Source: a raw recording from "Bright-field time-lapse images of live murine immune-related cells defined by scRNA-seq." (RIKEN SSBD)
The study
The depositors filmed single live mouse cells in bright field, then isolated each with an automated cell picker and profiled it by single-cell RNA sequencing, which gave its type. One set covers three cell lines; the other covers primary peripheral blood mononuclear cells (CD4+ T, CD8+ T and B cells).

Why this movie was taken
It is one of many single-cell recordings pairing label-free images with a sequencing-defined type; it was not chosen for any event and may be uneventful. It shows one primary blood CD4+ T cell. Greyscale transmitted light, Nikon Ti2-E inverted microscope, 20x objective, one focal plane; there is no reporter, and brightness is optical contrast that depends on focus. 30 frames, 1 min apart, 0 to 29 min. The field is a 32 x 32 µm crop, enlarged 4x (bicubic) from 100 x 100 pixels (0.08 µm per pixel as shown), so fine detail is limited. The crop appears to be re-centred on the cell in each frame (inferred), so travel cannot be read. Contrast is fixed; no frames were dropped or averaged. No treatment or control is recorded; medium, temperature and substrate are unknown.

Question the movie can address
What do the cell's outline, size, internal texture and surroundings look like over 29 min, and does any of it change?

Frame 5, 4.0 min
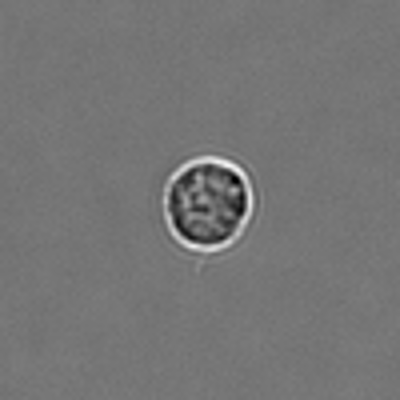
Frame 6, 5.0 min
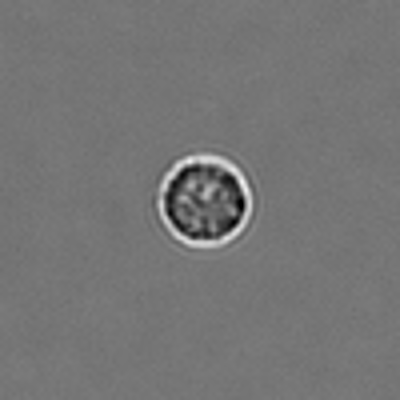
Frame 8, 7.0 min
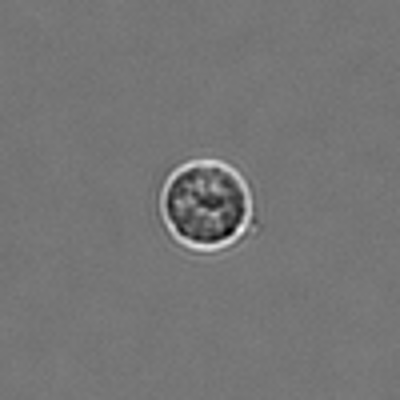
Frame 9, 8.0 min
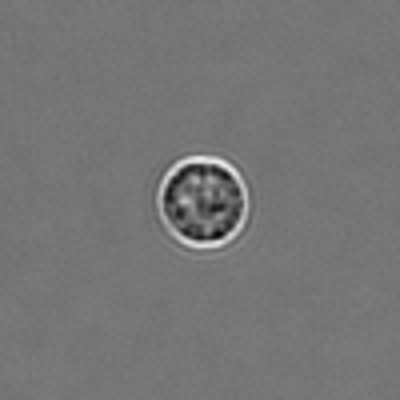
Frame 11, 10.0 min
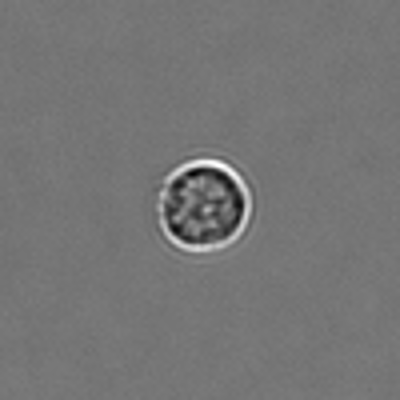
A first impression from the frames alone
All resolved external features lie beside the cell, which favours something attached to it over drifting debris. Seen: a thread (4 min), a speck (7), a faint streak (17), a forked fleck (18), a stub (24) and a forked projection (26) all lie within about 2 µm of the cell, and the rest of the field looks empty in every frame. Estimate: that ring is only about 7% of the area outside the cell, so six unrelated drifting objects would rarely all fall there. The sightings need not be independent, so no firm probability follows. Inference: the cell probably carries one or more appendages or adherent particles that rolling brings in and out of profile. This goes beyond the single-frame notes, which kept debris open each time. Candidates are a long protrusion, a membrane tether, an attached platelet (common in blood mononuclear preparations) or an adherent bacterium.

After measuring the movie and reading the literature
Something small probably clings to one T cell
In 9 of 30 one-minute frames a tiny thread, speck or stub shows just outside one round mouse helper T cell while the rest of the field stays empty, so it probably belongs to the cell or sticks to it, but the pictures cannot prove contact or say whether it is a cell projection, a platelet or a stuck fragment.

What cannot be tested comes first: one focal plane, one frame a minute and no label cannot prove that anything touches this cell, nor say what it is.

What is seen is solid. The round CD4+ T cell stays 7.5 µm across. All six marks that the first reader listed are in the pixels, 10 to 44 times the local spread, none more than about 2.1 µm out. With a stricter test, 9 of 30 frames carry a near mark at z>6 and none a far one. Two focus-matched cells score 0 of 30 each; a third scores only in the 4 frames when another cell visits. At z>4 the movies no longer separate well. The empty far field is informative, because the same method picks up distant specks in two other movies.

Could the image handling have made this? Enlargement and re-centring were the same in the control movies, which lack such marks, and the crop hardly moves over the faint background, so a camera or dish spot would recur in one place. It does not. The 27 min marks are probably fit residue.

Attachment is my reading, at about 75%. The rim is dimmer at the marks' angles than at random angles or at the same angles in other frames (p about 0.0001). But six marks carry that result, those at 4, 7 and 17 min do not show it, and a mark near the rim may dim it. Free debris stays possible. In the two movies with free specks about 3 of 22 lay close to a cell, more than area alone predicts. Two or three independent visitors, all near, would then be rare (0.02 to 0.003), but one lingering particle would not. These are post hoc sums. The ring is 4-5.5% of the outside area, not 7%.

The proposed mechanism, rolling that brings an object in and out of profile, is untested. Each mark is gone a minute later, and the interior texture matches its neighbour frame no better than a distant one (0.31 against 0.29). Tumbling, inner rearrangement and growth or withdrawal all fit.

Both main candidates are known. Lymphocyte microvilli reach several micrometres and move within a minute (PMC7516127); platelets occur on human CD4+ T cells, healthy donors included (PMC8720770). The record mentions neither and no source paper was found. What remains new is one unlabelled example in one mouse cell. Membrane and CD41 labels, faster frames, or platelet transcripts in this cell's profile would settle it.

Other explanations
1) Free debris passing or lingering, about 17%. Free specks exist in the dataset. Counting plate6_8 and plate6_96 specks by hand from a check, about 3 of 22 were within about 2 µm of a cell, all in plate6_96 (frames 2 and 3), about 14%, more than the ring's area share. On that figure two or three independent visits, all near, have probability about 0.02 or 0.003; on area alone 0.003 or 0.0002. A single lingering particle, at 14%, would not be surprising. All these sums are post hoc. Against: no far speck in 30 frames here; the free specks seen were round dots, not threads.
2) Optical, interpolation or outline-fit artefact, about 5% for the main set, likely for 27 min. Against: 0/30 in plate3_7 and plate2_10 processed the same way; strongest mark z 44.
3) Dirt fixed to camera or dish, about 1%: plate2_10 has such a smudge, same place in many frames; here marks scatter although the crop stays within about 14 px (1.1 µm) on each axis of the background pattern.
4) Tether to one fixed dish point, about 2%: marks move round the cell.

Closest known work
Nearest opened: PMC7516127 (passages), review: lymphocyte microvilli 50-550 nm wide, 100 nm to several µm long, dynamic within about a minute. Same: length and timescale. Differs: electron and fluorescence imaging, many per cell. PMC8720770 (passages): platelet-CD4+ T cell aggregates in PBMCs of healthy people and HIV patients. Same: particles on CD4+ T cells in PBMCs. Differs: human, labelled, no time-lapse shown in the passages read. PMC8222282 (passages): microvilli on human CD4+ T cells by expansion microscopy. PMC13622468 (abstract opening only): platelet contaminants separated from human PBMC doublets. Left as new: only one label-free, minute-by-minute example in a mouse CD4+ T cell; no new structure or mechanism.

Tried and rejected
Distance-mask residuals: a check crashed in plate6_8; a check missed most near marks because the mask swallowed or raised noise at the edge. Replaced by a check, then checked across thresholds. Rotation tracking by texture: null here, though it works on plate2_10 (0.88). Rim-gap counts per movie: plate3_7 has as many gaps as main (16 each), so gaps alone mean nothing; only their match to mark angles was tested. Angular clustering not significant. Native-pixel check: 9-35 native pixels past 5 SD near eight marks, but only 1 at 26 min; its circular radius lets the rim leak in, so it is not used as evidence. Near-edge scoring of plate6_8 and plate6_96 rejected: bulges and focus give 7 and 11 frames at z>6.

